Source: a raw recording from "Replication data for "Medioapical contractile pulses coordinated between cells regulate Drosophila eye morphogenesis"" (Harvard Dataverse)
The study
The authors film the apical surface of the retina in intact living Drosophila pupae, through the opened pupal case, during lattice remodelling. They study the actomyosin in the middle of the apical face (medioapical), as opposed to the junctions, of lattice cells. Each ommatidium has four cone cells and two primary pigment cells, framed by secondary (edge) and tertiary (corner) lattice cells and bristles.

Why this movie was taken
It is one of several recordings in which the medioapical network of one lattice cell was targeted with a 740 nm two-photon laser. Here the target is a secondary lattice cell, inferred to lie about 41% from the left and 78% from the top. The laser came after the 5th frame, between about 4 and 5 s (the paper gives 6 s). The eye is wild type apart from reporters (inferred). Grey is Utr-GFP, reporting F-actin (inferred); a second recorded channel was not deposited. Single confocal plane, 85 frames, 1 s apart, 0 to about 84 s, 0.085 µm per pixel (field about 13 by 23 µm). Age is not in the file. Images are smoothed; black borders are probably from drift correction, and overall brightness can change with bleaching or focus.

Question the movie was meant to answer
What, if anything, happens to F-actin and to the shape of the targeted cell and its neighbours after the laser is aimed at its medioapical actomyosin?

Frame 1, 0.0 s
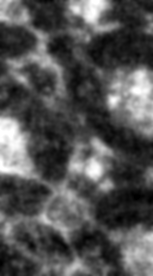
This is the apical surface of a living pupal eye, where a single-layered epithelium is settling into a honeycomb lattice. The strongly Utr-GFP-labelled patches are probably the F-actin-rich cone cell groups at the ommatidial centres, and the dim territories around them the broad apices of primary pigment cells. Narrow lattice cells fill the space between ommatidia. The compact cluster of intense F-actin just above the target is perhaps a bristle group, though one marker cannot settle this.

In lattice cells, F-actin lines the adherens junctions and also forms a medioapical meshwork under the free surface. From work in this and other epithelia, myosin II pulls on such networks in pulses, drawing junctions inward against the pull of neighbours and the cell's own resistance to deformation. Disrupting the meshwork tests whether it carries tension that holds the apex small: if so, the apex should widen and its neighbours should yield.

Before the laser, the inferred target is a small rounded apex, roughly 3.5 µm across, with a junctional F-actin rim and a moderately dense, patchy meshwork spanning its middle. Its borders continue into actin-lined contacts with neighbours, so it appears intact and mechanically connected. One frame cannot show whether it is contracting, relaxing or steady.

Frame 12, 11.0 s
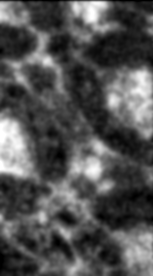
The laser has opened a hole in the target cell's medioapical F-actin, and the apex is already giving way. The meshwork spans the apex through 4 s; in the first frame after the laser, at 5 s, its lower half has a gap, which deepens and spreads until it is an oblique void nearly 2 µm long by 11 s. Bleaching should be deepest right after the pulse, so growth over several seconds fits a severed network better: probably the cut edges retract under myosin tension, perhaps with F-actin disassembly. A local dip of the surface out of this single plane could contribute.

The damage is partial. F-actin persists in the upper apex and at the vertices, although the junctional band between the two lower-left vertices has become fainter, so the cut may have affected that junction too. Those vertices, steady before the laser, move apart from about 1.9 to 2.5 µm, fastest in the first seconds, and the apex gains roughly a fifth in area. That is what a cell does when an inward pull is lost and its neighbours still pull outward. In frog epithelium, cutting medial-apical F-actin likewise lets the apex open within seconds (PMC6424563). More distant lattice cells show no clear response.

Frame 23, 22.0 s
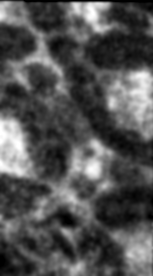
The target cell's medioapical network has not repaired by 22 s, and the apex keeps yielding, most of all on its damaged side. The gap in F-actin spreads toward the left vertex from 13 s and persists as a dark, bent void about 3 µm long. Most of the surviving F-actin forms an arched band above it, clearest at 18-20 s, probably actin that recoiled or was pulled toward the intact upper junctions, although new assembly there is possible.

The two lower-left vertices continue to part, from about 2.5 to 3 µm, more slowly than just after the laser but without a stop, while the upper vertex holds still. A fast start followed by slow creep is how a tense, viscous apex relaxes: with the meshwork cut, less tension draws these vertices together, while neighbours still pull outward. The weakened junctional band between them could contribute just as well, so the widening cannot be assigned to medioapical loss alone. Lattice cells farther away keep their shapes, so any mechanical effect stays local.

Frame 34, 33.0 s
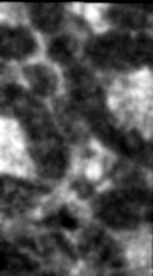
The target cell goes on relaxing slowly and does not repair. Its lower-left vertices separate further, from about 3 to 3.5 µm, as the left vertex slides away along its border and the lower vertex moves toward the neighbour below; the right and upper vertices shift much less. The medioapical gap keeps its length near 3 µm but gains area as its left arm fills out and darkens around 28-31 s, and by 33 s it is a blunt triangle. The slowing pace fits an apex in which the remaining F-actin arch, junctions and viscous drag take up more of the neighbours' pull, though that pull may also be running down.

Nearly 30 s after the laser, no meshwork has refilled the gap, and a void that still enlarges is hard to explain by bleaching alone. A surface dimpled out of this plane remains possible. The cell shows no clear purse-string or actin pulse yet.

More distant lattice cells keep their shapes. The thin junction-like line that sharpens well above the target at 31-33 s probably reflects focus.

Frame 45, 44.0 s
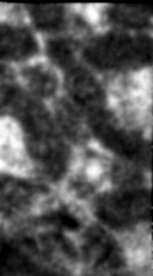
The target cell keeps widening slowly about 40 s after the laser, with its medioapical F-actin still missing on the damaged side. The lower-left vertices part from about 3.5 to 4 µm and the apex is now roughly 1.6 times its starting area, so relaxation has slowed but not ended. The void changes from a blunt triangle to a flatter, oblique slot around 37-38 s and then keeps that form, with its darkest part at the lower right. As the lower vertex moves away, the apex is drawn out along this slot, so the change of form probably reflects the stretching cell more than a rearrangement of the surviving meshwork. No F-actin ring or steady infilling appears, so repair, if begun, is not visible in this plane.

The F-actin arch persists at an unchanged level, its right limb reading as a continuous band with a patchy meshwork beneath. It therefore neither disassembles nor visibly reinforces while the cell around it stretches. Distant lattice cells still show no coordinated shape response.

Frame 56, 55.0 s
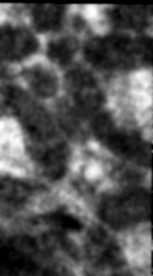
The target cell is still relaxing 50 s after the laser, now as a slow creep: its lower-left vertices reach about 4.5 µm apart, more than twice their starting distance, and its apex about 1.7 times its starting area. The medioapical F-actin gap does not close. It broadens as the cell widens and remains darkest at its lower right, although the tissue below the target also dims, so its lower edge is hard to place. Steady widening without recoil suggests that little inward tension is left across the damaged side, and that drag and the remaining junctions set the pace.

The surviving F-actin arch holds. Its level and its patchiness stay within the range seen since 20 s, so there is no sign that new filaments reinforce this presumably load-bearing edge. The arch does not advance into the gap, so repair has not begun. More distant lattice cells show no coordinated shape change.

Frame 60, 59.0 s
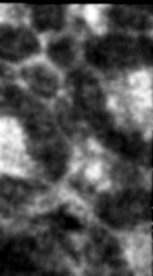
The target cell shows no new response over these 4 s, which at its present rate of creep should move its vertices by only about 0.1-0.2 µm. The medioapical gap in F-actin keeps its form and its darkest lower-right end, and no actin ring or infilling appears.

The surviving arch still flickers in its detail, with F-actin somewhat stronger at the top, where it meets the neighbours' junctions, and patchier just inside its right border. Such flicker fits a network that is turning over, but it is no larger than in earlier intervals, and lattice cell borders well above the target also sharpen at 59 s, so noise and focus could explain it. The arch as a whole neither gains nor loses F-actin, so the load it probably carries is met without visible reinforcement.

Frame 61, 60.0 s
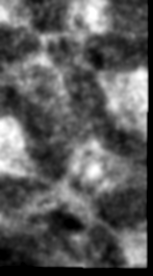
The target cell shows no clear response across this step; what changes is the recording. The field brightens by about a fifth at once, the dim lattice apices far above gain most, their thin F-actin outlines soften into a grainy signal, and the image borders jump. Actin could not remodel in so many cells together within a second. The section may have moved toward the medioapical cortex, but a sister recording makes a similar step late in its run, so a second series taken with other settings, perhaps combining several planes, has probably been joined on here. The true interval across the step is then unknown.

The medioapical gap survives the step, with similar size and its darkest part still at the lower right, and the target's vertices lie close to where they were. That suggests the F-actin loss is not confined to one exact focal level, although a dimpled surface remains possible. The arch over the gap looks more mottled, but this cannot be read as disassembly.

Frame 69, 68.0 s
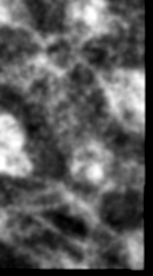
The target cell still has not repaired and now stretches visibly further. Its lower-left vertices move from about 5 to 6 µm apart, against 1.9 µm before the laser, and the medioapical F-actin gap lengthens to about 4 µm, with no ring or steady infilling. From frame to frame the whole tissue now changes roughly ten times as fast as before 60 s, so the labels probably understate the time that passes, and this stretching need not be faster than the earlier creep.

By 67-68 s the gap is straighter-sided and bounded below by a thin, continuous F-actin line from the left vertex toward the lower right. That line probably marks the target's lower junction. Actin could have been recruited there, but thin borders also appear in neighbouring cells and sharpen well above the target, so the imaged level has probably become more junctional. If so, the border that looked faint after the laser may be at least partly intact, which would favour medioapical loss over junction damage as the cause of the widening.

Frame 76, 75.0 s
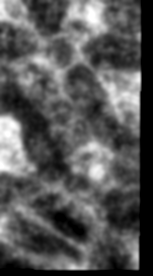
The target cell still shows no repair and reaches the greatest stretch seen so far: its lower-left vertices are about 6.4 µm apart, over three times their original distance. Its medioapical F-actin gap stays about 4 µm long and darkest at the lower right, with no ring closing around it. From 73-75 s the area under the left part of the arch also darkens, leaving a faint F-actin strand between it and the main void. The remnant meshwork could be thinning as the apex is drawn out, but lattice cells far above gain crisp, nearly closed junctional outlines in the same frames, so the section has probably moved further into the junctional level. Dim apical interiors, including that of the slender neighbour below, are therefore weaker evidence of F-actin loss at this depth.

The target's lower junction now runs straight and unbroken between its vertices, so it was probably not severed, or has since recovered. Its straightness fits a border under tension, stretched between vertices that have moved apart, but does not measure that tension. The real time elapsed since the laser remains uncertain, because the tissue still changes much more per frame than it did before 60 s.

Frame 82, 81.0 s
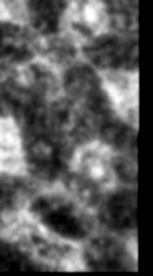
The target cell's widening now reverses along its long axis, while the slender neighbour below fills with F-actin. The shared lower junction, about 6.5 µm long until 79 s, shortens to roughly 5.5 µm by 81 s and bows toward the neighbour, whose apical F-actin nearly doubles over 76-81 s. Lattice cells far above do not brighten in these frames, so focus alone is unlikely to explain the rise, although a local tilt of the surface could add to it. An actin pulse in the neighbour is the likeliest reading: it would shorten the junction the two cells share and pull it away from a target that resists less. In the amnioserosa, medial pulses recur every 1.5-6 min (PMC4656187), so this seemingly rapid change also fits a real frame interval longer than the labels show.

The medioapical gap becomes one broad oval, about 4-5 µm long, as the remnant strand that split it at 75 s breaks up over 77-80 s; the surviving meshwork has probably thinned or been pulled to the edges. No ring closes around it. A neighbour rich in meshwork beside a target without it favours real F-actin loss over a focal effect.

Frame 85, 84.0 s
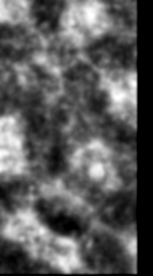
The target cell ends the recording unrepaired but partly drawn in again. The junction it shares with the slender neighbour shortens further, to a little under 5 µm, as the lower vertex moves back toward the middle of the cell, and the medioapical F-actin gap shrinks slightly from its largest extent without being refilled. Along the gap's upper side, a faint F-actin haze spreads below the arch by 83-84 s, leaving the darkest part at the lower right. This could be the first regrowth from the surviving network, or the same network gathered as the apex narrows, but it is too brief and weak to call repair.

The neighbour's apex fills further, its small gaps shrinking until the lower junction blends into a dense meshwork with more than twice the F-actin signal it had at 76 s. Distant lattice cells do not brighten with it, which favours an actin pulse in this cell over a change of focus. A contracting neighbour would shorten the shared border, and this may be what narrows the target.

Overall, the target lost F-actin lastingly and widened steadily while more distant lattice cells kept their shapes. This fits medioapical actomyosin holding the apex small, but does not measure its tension.

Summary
In the pupal eye, lattice cells fill the space between ommatidia. F-actin lines their junctions and forms a medioapical meshwork, on which myosin II is known to pull in related epithelia. At 0-4 s the target's small rounded apex, about 3.5 µm across, was spanned by this meshwork. By 5 s, just after the laser, a gap opened in its lower half, and it grew to nearly 2 µm by 11 s and about 3 µm by 22 s. The apex widened at once and kept widening at a falling pace: the two lower-left vertices, 1.9 µm apart before the laser, were about 2.5 µm apart at 11 s, 3 µm at 22 s and 4.5 µm at 55 s, when the apex had about 1.7 times its starting area. An F-actin arch persisted above the gap, probably bearing load. At 60 s the recording itself changes, probably to a second series with a longer, unknown interval. In it the vertices reached about 6.4 µm apart. Then the slender neighbour below filled with F-actin, and the shared junction shortened to a little under 5 µm. No ring closed the gap. More distant lattice cells kept their shapes.

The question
Largely answered for this cell. The target's loss of medioapical F-actin is clear: the meshwork is present at 0-4 s, absent from the damaged side at 33 and 59 s, and still missing at the end despite the change in imaging. The shape response is clear too: the apex relaxes rapidly for some seconds, then creeps wider through 59 s, while distant vertices show no such trend. This fits medioapical actomyosin holding the apex small against its neighbours. One neighbour gained F-actin late and the target then narrowed, so neighbours may respond in turn. A sister recording with a secondary lattice cell target shows the same darkening and widening. Without a myosin or junction channel or an unablated control, the movie cannot isolate medioapical tension from junction damage or surface dimpling, and times after 60 s are uncertain.

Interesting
1. The target does not visibly repair its meshwork. In two sister recordings the dark cell also stays dark to about 180 s. Actin nucleation or cortex attachment may be impaired, or the surface dimpled. Persistence is fairly certain, its cause not. Longer z-stacks with a membrane marker, and graded laser doses, would separate injury from slow regrowth.

2. The slender neighbour more than doubles its apical F-actin between 76 and 84 s while distant lattice cells do not brighten, and the junction it shares with the target shortens. It could be contracting in response to its stretched, softened neighbour, or pulsing as usual. In a sister recording the cell beside the target also gains F-actin gradually. Confidence is moderate for the rise, low for the cause, because a local tilt could add to it. Z-stacks with myosin and Utr reporters, compared with unablated pairs, would test this.

3. The gap starts off-centre, and the widening is greatest on that side, while F-actin survives as an arch joined to upper junctions that hardly move. Tension or anchorage may be uneven across the apex, or the laser may simply have hit low. Confidence is fairly high for the pattern, low for the cause. Cuts at mapped positions, with flow tracking and myosin inhibition, would distinguish these.

